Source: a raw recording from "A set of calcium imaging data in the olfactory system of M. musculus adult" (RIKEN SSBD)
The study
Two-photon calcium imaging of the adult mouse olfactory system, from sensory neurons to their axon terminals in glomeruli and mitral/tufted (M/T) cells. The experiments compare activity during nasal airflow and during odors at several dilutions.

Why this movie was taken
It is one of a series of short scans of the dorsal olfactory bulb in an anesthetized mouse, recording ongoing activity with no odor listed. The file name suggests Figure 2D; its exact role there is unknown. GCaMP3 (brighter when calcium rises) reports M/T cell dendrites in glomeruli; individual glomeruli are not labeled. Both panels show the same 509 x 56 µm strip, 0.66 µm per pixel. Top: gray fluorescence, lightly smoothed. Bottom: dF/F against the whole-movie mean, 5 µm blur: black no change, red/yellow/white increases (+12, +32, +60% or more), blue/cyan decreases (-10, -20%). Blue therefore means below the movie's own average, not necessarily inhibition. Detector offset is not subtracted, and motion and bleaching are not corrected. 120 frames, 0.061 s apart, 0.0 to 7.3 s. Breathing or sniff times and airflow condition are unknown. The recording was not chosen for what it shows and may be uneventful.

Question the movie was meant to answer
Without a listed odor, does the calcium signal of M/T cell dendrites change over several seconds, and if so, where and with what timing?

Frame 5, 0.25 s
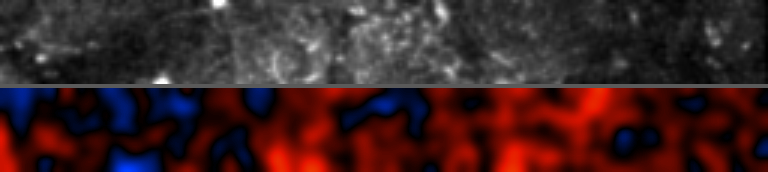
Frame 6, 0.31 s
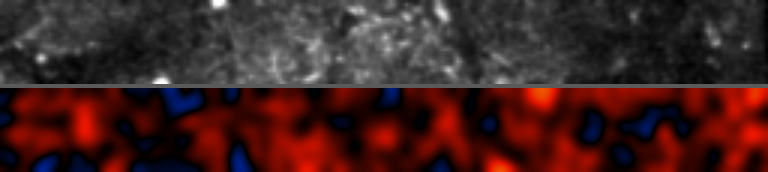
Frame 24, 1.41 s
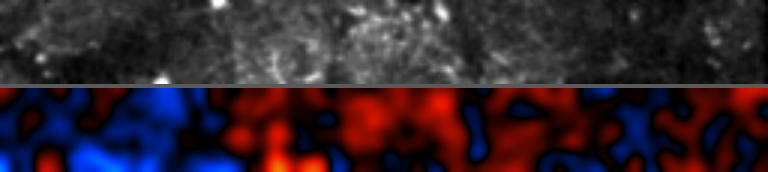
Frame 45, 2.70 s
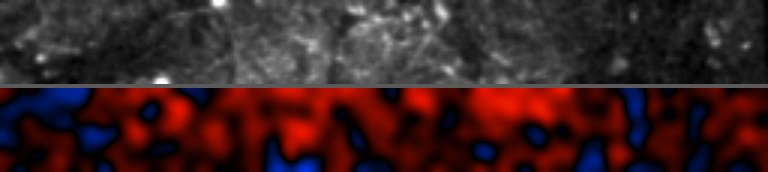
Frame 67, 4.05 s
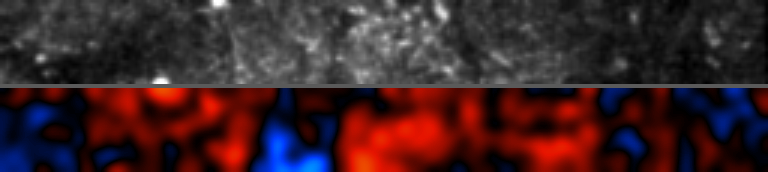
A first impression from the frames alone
The few processes brighten before the whole glomerulus-like block enters its high state, twice, and fade before it leaves. The processes finish brightening by about 0.5 s, before the block's strong peaks at 0.86-0.92 s. They begin to fade near 1.7 s, before the block's last strong peak at 1.90-1.96 s and its low period. They return from about 5.7 s, when most of the block is still low, and the block climbs only from about 6.13 s and peaks at 6.81-6.87 s. A small set of dendrites in a sustained state could set the gain of the glomerulus for fast, possibly airflow-paced input, for example through dendritic glutamate release or external tufted cell drive; this is inference. A slow focus shift could mimic the lead if it reveals the processes before brighter neuropil. Two onsets and one offset are too few for a statistical claim.

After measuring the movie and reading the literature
Dendrites switch with their glomerulus; order unresolved
In one smell-processing unit of one anesthetized mouse, two dendrite-like processes dimmed once and brightened once over seven seconds while the tissue around them shifted slightly the same way, but the film is too short to show which goes first.

The claim needs many switches to show order, and this movie has one complete fall and one complete rise, in one block. That test cannot be run. What follows concerns one block of one movie.

In an anesthetized mouse olfactory bulb with no odor listed, a block of neuropil, probably a glomerulus, contains two processes that behave like a slow switch. Contrast with their surround is about 63 units early on, 15 for some three seconds, then 60 again. The two vary together (r 0.96), and weakly so after the slow part is removed (0.25, p = 0.007), so they may belong to one cell; this is inference.

The surrounding block shifts too, by 8.7%, and by 8.2% when everything within 40 display pixels of the processes is removed. Blur therefore does not explain it. Neighbours shift about half as much, and the right border is not sharp. With the neighbours regressed out, the block still follows the processes, p 0.014-0.053, on only about one cycle. Some landmarks also dip by about a tenth, so slight focus drift is not excluded, though others and overall sharpness hardly change.

The order is unresolved. All point lags put the processes first, 0.06-0.49 s, and all intervals include zero. A simulated block with no lag gives at least the observed lag in 22-48% of runs. The clearest asymmetry, processes crossing threshold at 5.70 s and the block at 6.31 s, is ordinary at zero lag (P = 0.42), because a small shift under a large 2.9 Hz beat takes longer to detect. The movie is equally poor at excluding a lead: an injected half-second lag is recovered only loosely, and not at all from the rise alone. My earlier statement that such a lead would have been seen is withdrawn.

Two details should be corrected. The film opens with the processes already well above their low level, so there is one complete onset, and they brighten until about 1.2 s. The proposed gain effect came out against: the beat is no larger in the high state (SD 3.4 vs 3.6).

Elsewhere, only one or two of ten slow structures follow their surround and five go the opposite way; the two that follow do not lead. So the pattern is not general.

Slow mitral-cell bursts with respiratory entrainment are known in anesthetized rats, the nearest paper opened. What is left as new is small: one block whose neuropil shifts weakly with two processes. Cause, cell identity and order are untested. The likely source paper, Iwata et al. 2017 (cited), could not be read.

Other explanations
1. Real process-first lead of 0.1-0.5 s (local leader, external tufted drive or dendritic glutamate): about 15%. For: consistent sign. Against: zero lag gives the same estimates in 22-48% of runs; 1 rise and 1 fall; 0 of 2 movies repeat it. Not excluded, since power is poor. No test of cause is possible.
2. Chance coincidence of slow drifts in processes and block, with no shared activity: about 15%. For: about one cycle, and 1-2 of 10 structures elsewhere follow their surround. Against: p 0.014-0.053 after removing neighbours.
3. Regional or wider drive shared with neighbours: about 5% as the whole account. For: neighbours rise 4.5-4.7%, and their best lag is near or before the processes overall (-0.25 and 0.06 s) and at the fall (-0.25, -0.18 s), although the rise fit runs to its limit. Against: a block-specific part remains.
4. Focus shift: about 3%. Against: lateral shift at most 0.3 display pixel; spot338, spot40, fil500 and sharpness change little. For: cell440, spot355 and spot715 dip by about 8-12% in the low period and correlate 0.66-0.72 with the processes, the blob at x 312 goes the opposite way (r -0.83), and so does a streak at x 200. Small z motion is not excluded.
5. Blur or scattered light from the processes: about 2%. Against: noise correlation falls to 0.04-0.05 by 12 display pixels, and the shift is 8.2% beyond 40.
6. Gain control of the beat: came out against (3.4 vs 3.6; SD by 12-frame windows 2.4-4.1 with no high-state plateau).

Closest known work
NEAREST OPENED: PMC4254087 (passages read): mitral cells of urethane-anesthetized rats fire spontaneously in prolonged bursts, entrained by respiration within the burst, asynchronous even between adjacent cells. Same: slow on/off states of single output neurons under anesthesia without odor. Differs: spikes, rat, bursts typically over 100 s, no glomerular neuropil. WHAT IS LEFT AS NEW: only that, in one block, surrounding neuropil shifts weakly with the processes; order and cause are untested.
PMC8664379 (passages read): in slices, stimulating one external tufted cell occasionally evokes a glomerulus-wide long-lasting depolarization; chemical excitation between tufted cells is weak. It cites Carlson 2000 (PMC6772924, tried, not in the open collection).
PMC8059884 (passages read): tonic and inhalation-linked glutamate signals at M/T tufts, and spontaneous transients without odor matched in calcium; whole-glomerulus ROIs.
PMC6597857 (passages read): inhalation-linked M/T calcium, with baseline activity that can fluctuate within a trial.
PMC3778317 (passages read): basal forebrain stimulation raises M/T rates for 2-35 s without changing the rhythmic pattern; evoked.
PMC13116878 (passages read): stable glomerulus-specific basal activity, similar among elements of one glomerulus; awake.
PMC7244196 (abstract only): infra-slow synchronous ensembles in the accessory bulb.
None of the passages read reports a process-first lead.

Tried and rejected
Withdrawn: my earlier statement that a half-second lead would have been seen; it relied on a noise model that left out slow residual and fails with the full residual. Peak timing from frames: rejected, since the 0.345 s beat sets when peaks occur. Threshold gap: arises at zero lag. Gain change: none. Neighbour-beat regression for lag: imprecise. Script error in a check, rerun as a check.
COULD PROCESSING HAVE MADE IT? The gray panel is 8-bit, gamma 0.8, lightly smoothed; I linearized it, so percentages are approximate and detector offset remains (true dF/F may be larger). Saturation is 0.05% of pixels and there are no duplicate frames. Spatial smoothing does not explain the block shift. I saw no positive frame-to-frame noise correlation (-0.19 at lag 1), though this was after high-pass filtering, which pushes it negative. I did not use the whole-movie-mean dF/F panel for timing. The 7.3 s excerpt limits the count to one fall and one rise. Choosing the processes by their early-minus-middle difference favours finding a large change in them; the masked block was not chosen that way, but the high and low windows were.

